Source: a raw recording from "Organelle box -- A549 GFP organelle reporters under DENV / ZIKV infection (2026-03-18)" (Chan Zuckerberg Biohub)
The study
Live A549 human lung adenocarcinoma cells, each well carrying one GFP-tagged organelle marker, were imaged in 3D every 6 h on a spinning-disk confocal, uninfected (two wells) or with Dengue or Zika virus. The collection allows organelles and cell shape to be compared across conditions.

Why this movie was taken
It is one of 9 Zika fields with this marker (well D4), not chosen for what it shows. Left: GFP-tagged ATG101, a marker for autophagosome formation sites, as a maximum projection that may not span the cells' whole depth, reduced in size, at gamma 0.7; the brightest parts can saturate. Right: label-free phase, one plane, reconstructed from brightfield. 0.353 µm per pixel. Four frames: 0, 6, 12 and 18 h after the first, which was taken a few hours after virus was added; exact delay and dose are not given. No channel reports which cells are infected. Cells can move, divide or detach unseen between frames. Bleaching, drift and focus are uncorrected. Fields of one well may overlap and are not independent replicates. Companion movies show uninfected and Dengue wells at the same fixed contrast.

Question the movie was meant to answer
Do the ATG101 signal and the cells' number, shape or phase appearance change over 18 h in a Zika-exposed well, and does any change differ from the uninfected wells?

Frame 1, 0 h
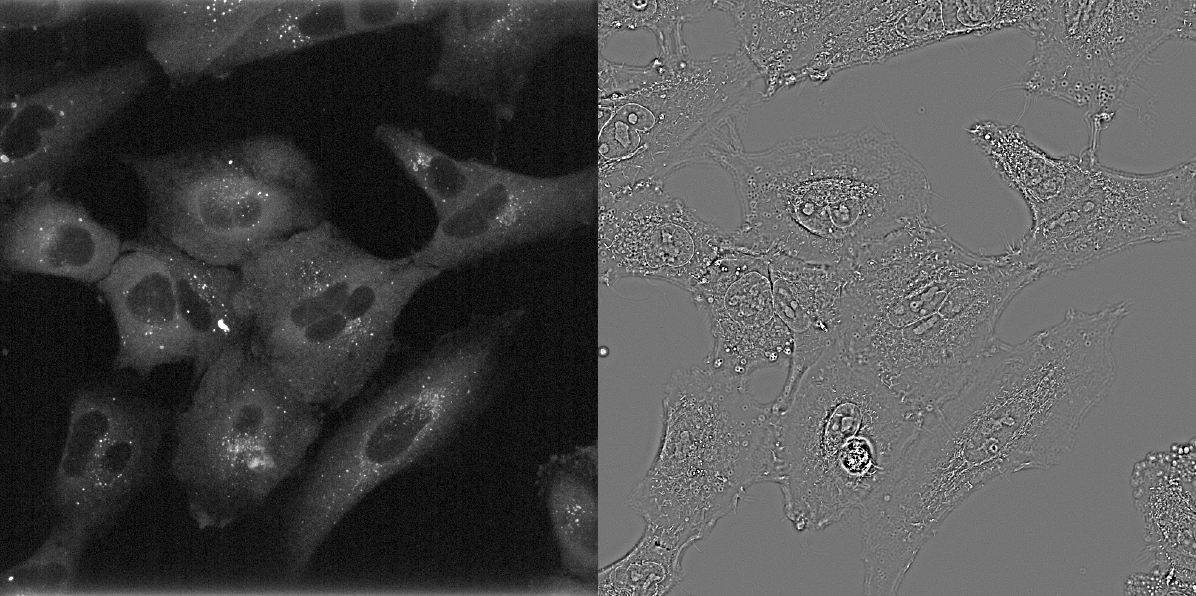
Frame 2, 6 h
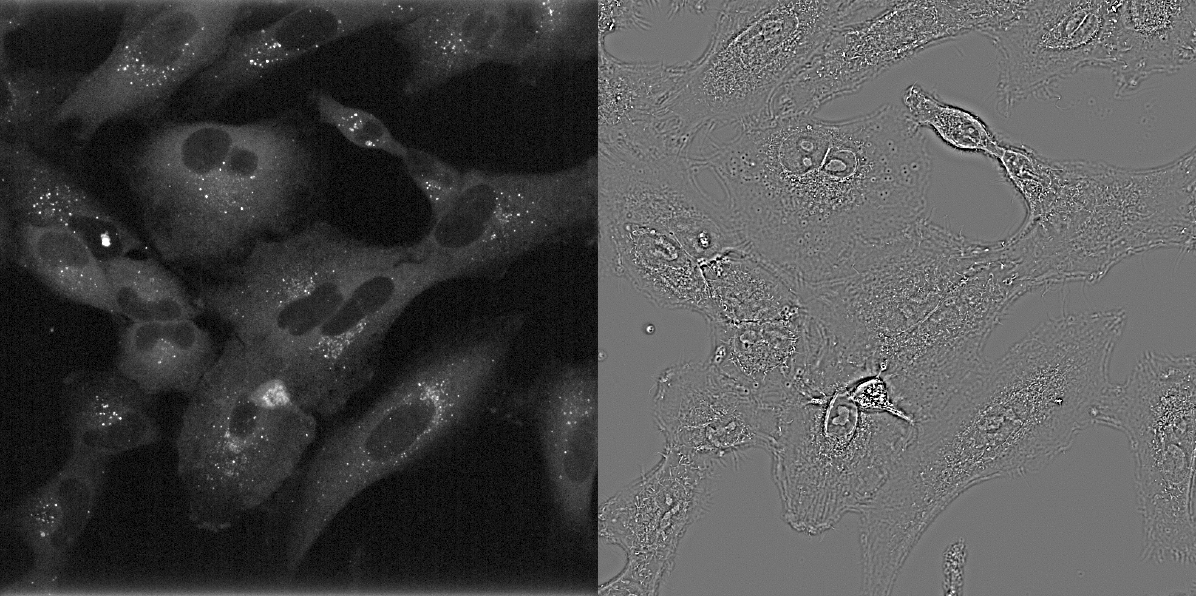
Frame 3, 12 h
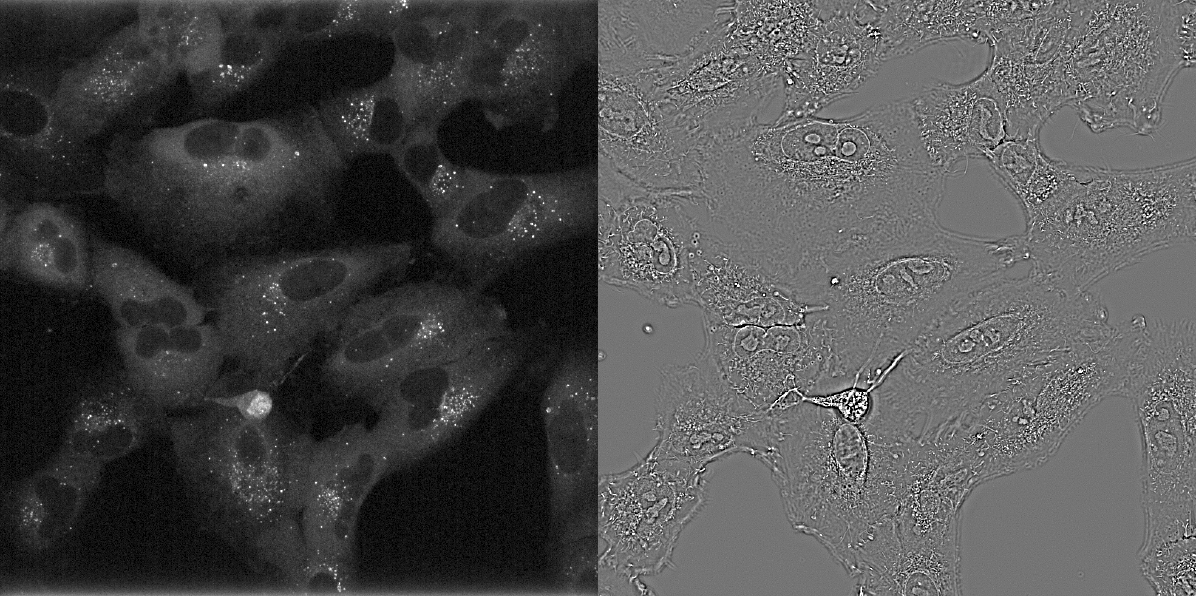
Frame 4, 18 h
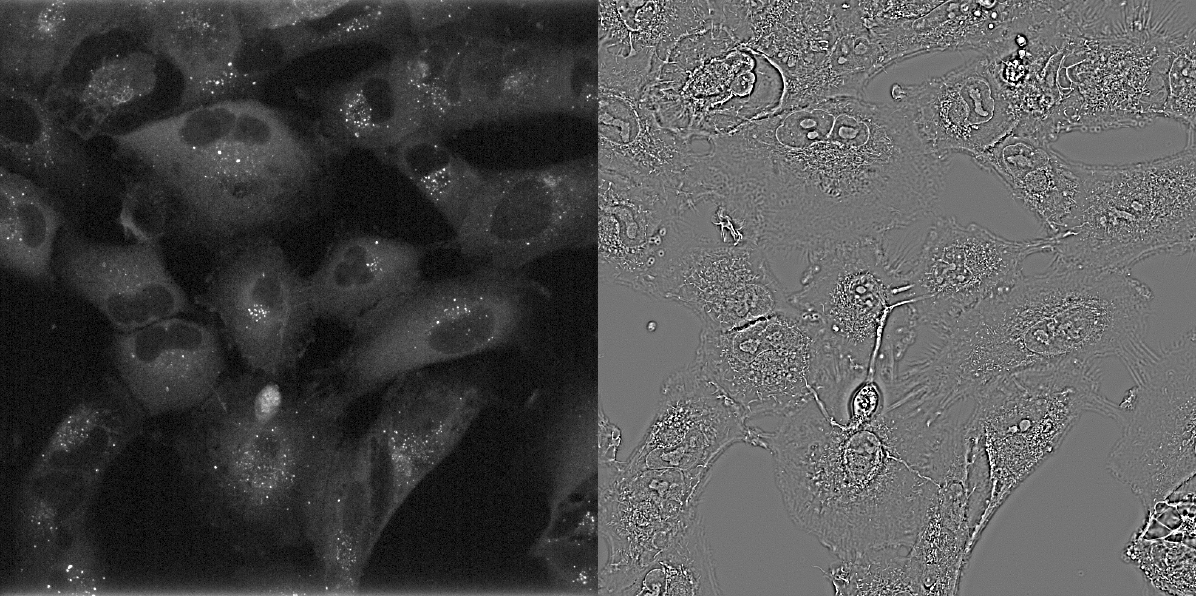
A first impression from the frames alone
A compact, puncta-bearing cell sits inside a crescent-shaped, ATG101-poor space at 18 h. Between 12 and 18 h this cell changes from elongated to compact, and a clear crescent with a sharp phase border surrounds it. The cell keeps speckled ATG101, so it has not visibly lysed. Zika can cause ER-derived vacuolation in infected cells, but the space could also be a cell-in-cell vacuole or a gap left by retraction, since part of it was cell-free at 12 h. The outer border has no continuous ATG101 coat, which gives no support for an enlarged initiation site.

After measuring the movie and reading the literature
A shrunken cell inside a dark, sharp-edged space
One lung cancer cell in a Zika-exposed well became compact by 18 h and lay within a dark, sharp-edged space; the likeliest reading is that it shrank beside and away from its neighbours, but whether the space is open, and whether the virus was involved, could not be tested.

What cannot be tested comes first: the two-panel movie has no z-stack, membrane label, infection or death marker, and no frame between 12 and 18 h. Nothing here shows that the space is open, that it is a vacuole, or that virus caused it. The finding is one cell in one frame.

A549 cells normally lie flat and shift their edges over 6 h. At 18 h one presumed former elongated cell is a compact, refractile body of about 400 µm² with dark space on two sides. The space measures 409-599 µm² depending on threshold. Its GFP, 0.036-0.052, is far below the body (0.155) but above medium (0.026-0.028).

Mapping it back gives two histories. The right/lower arc was 72-75% cell-free-looking at 12 h. The upper-left arc was only 12-13% so, a result that speaks against a simple leftover gap; by eye, it was covered by this cell's own thin lamella. Contraction explains both arcs, and streaks at the left resemble retraction fibres. Against it stand the smooth convex right border, GFP above medium, rough phase texture, and small rimmed blisters at the cell's lower-left. A membrane balloon therefore remains a real rival. No host nucleus is seen for a cell-in-cell figure, but engulfment between frames is not excluded.

Puncta persist in the body, possibly somewhat fewer. The outer border shows no clear ATG101 rim, by a profile that does detect the small blister's rim, apart from a weak bump below. This neither supports nor excludes an entotic wall, which is not expected to carry this factor (inference).

Zero of five other movies has a clear equivalent; two looser lookalikes are in Zika fields. High-contrast phase area is higher in 3 of 3 Zika fields than in 2 of 2 uninfected fields at 18 h, but an uninfected field at 0 h matches them, and only one Zika well exists.

Projection matters: a maximum projection can hide a dark lumen beneath bright cytoplasm and cannot show a roof, and phase is one plane whose reconstruction may sharpen borders. It could not readily create the matching cell outline and dark space in both channels; drift is at most 5 px. The 6 h excerpting could have joined different cells into one history.

The nearest paper opened is PMC5624876. Nothing new is established: an ordinary contraction is likeliest. The archived z-stack and a blind count in all fields would settle it.

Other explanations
1. Balloon or large bleb of the cell's own membrane: about 17%. For: convex smooth border, GFP slightly above medium, small blisters. Against: the body keeps cytosolic GFP and puncta; the right/lower arc was mostly a gap before; the border matches neighbour edges.
2. Virus-associated vacuolation including the large space: about 8%. For: small GFP-rimmed compartments in the same cell region. Against: no clear GFP rim round the large space, by a profile that finds the small rims. A rim thinner than the resolution is not excluded. No infection marker.
3. Cell-in-cell vacuole: about 10%. For: compact cell in a smooth-walled space; known in epithelial tumour monolayers (PMC5624876). Against: no crescent-shaped host nucleus seen, several cells appear to border the space, and the right/lower arc was mostly a gap at 12 h. An earlier gap does not exclude engulfment in the next 6 h.
4. Mitotic rounding: about 3%. Against: puncta and nucleolus-like bodies, irregular outline; metaphase cells in an uninfected field look different.
5. Artefact of projection or processing: about 2% for the whole pattern.

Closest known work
Nearest opened: PMC5624876 (passages), entosis in A431 and MCF7 monolayers, 1.5-2% of cells: compact inner cell in a large vacuole, crescent-shaped host nucleus, later shrinkage. Same: a compact cell in a clear space. Differs: enclosure proven there, not here; no virus in the passages read. Left as new: nothing established; only ATG101 in one such-looking cell in a Zika-exposed well.
PMC7508361 (passages): vacuolation in Zika-infected myoblasts at 48 h, called reminiscent of paraptosis. Differs: cell type, time, electron microscopy, known infection.
PMC9555206 (passages): virions around vacuoles at 9 and 16 h in Zika-infected neural progenitors, more vacuoles at 72 h. Differs: cell type and scale.
PMC9431523 (passages): Zika cytopathic effect in A549 by impedance, at baseline by 76 h. Differs: population measure.
PMC7822940 (passages): entotic vacuole pH and LC3; no ATG101 or virus in the passages read.
PMC9667116 (not opened; search opening only): Zika activates ULK1 through AMPK in Huh7 cells.
PMC5470047 (Monel 2017): could not be opened; known through its citation in PMC7508361.

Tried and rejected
Automatic search for enclosed islands missed the known case; unused. Nuclear GFP exclusion as a death test: nucleus/cytoplasm about 0.80 at 18 h, 0.78 for the presumed same cell at 6 h, 0.47 in a flat neighbour; uninformative. Phase flatness for openness: inconclusive and partly against. High-contrast area as a Zika signature: not specific, since 0 h fields including an uninfected one reach similar values. First crescent mask included a medium hole and was redone. ZIKV_7 not opened (limit).

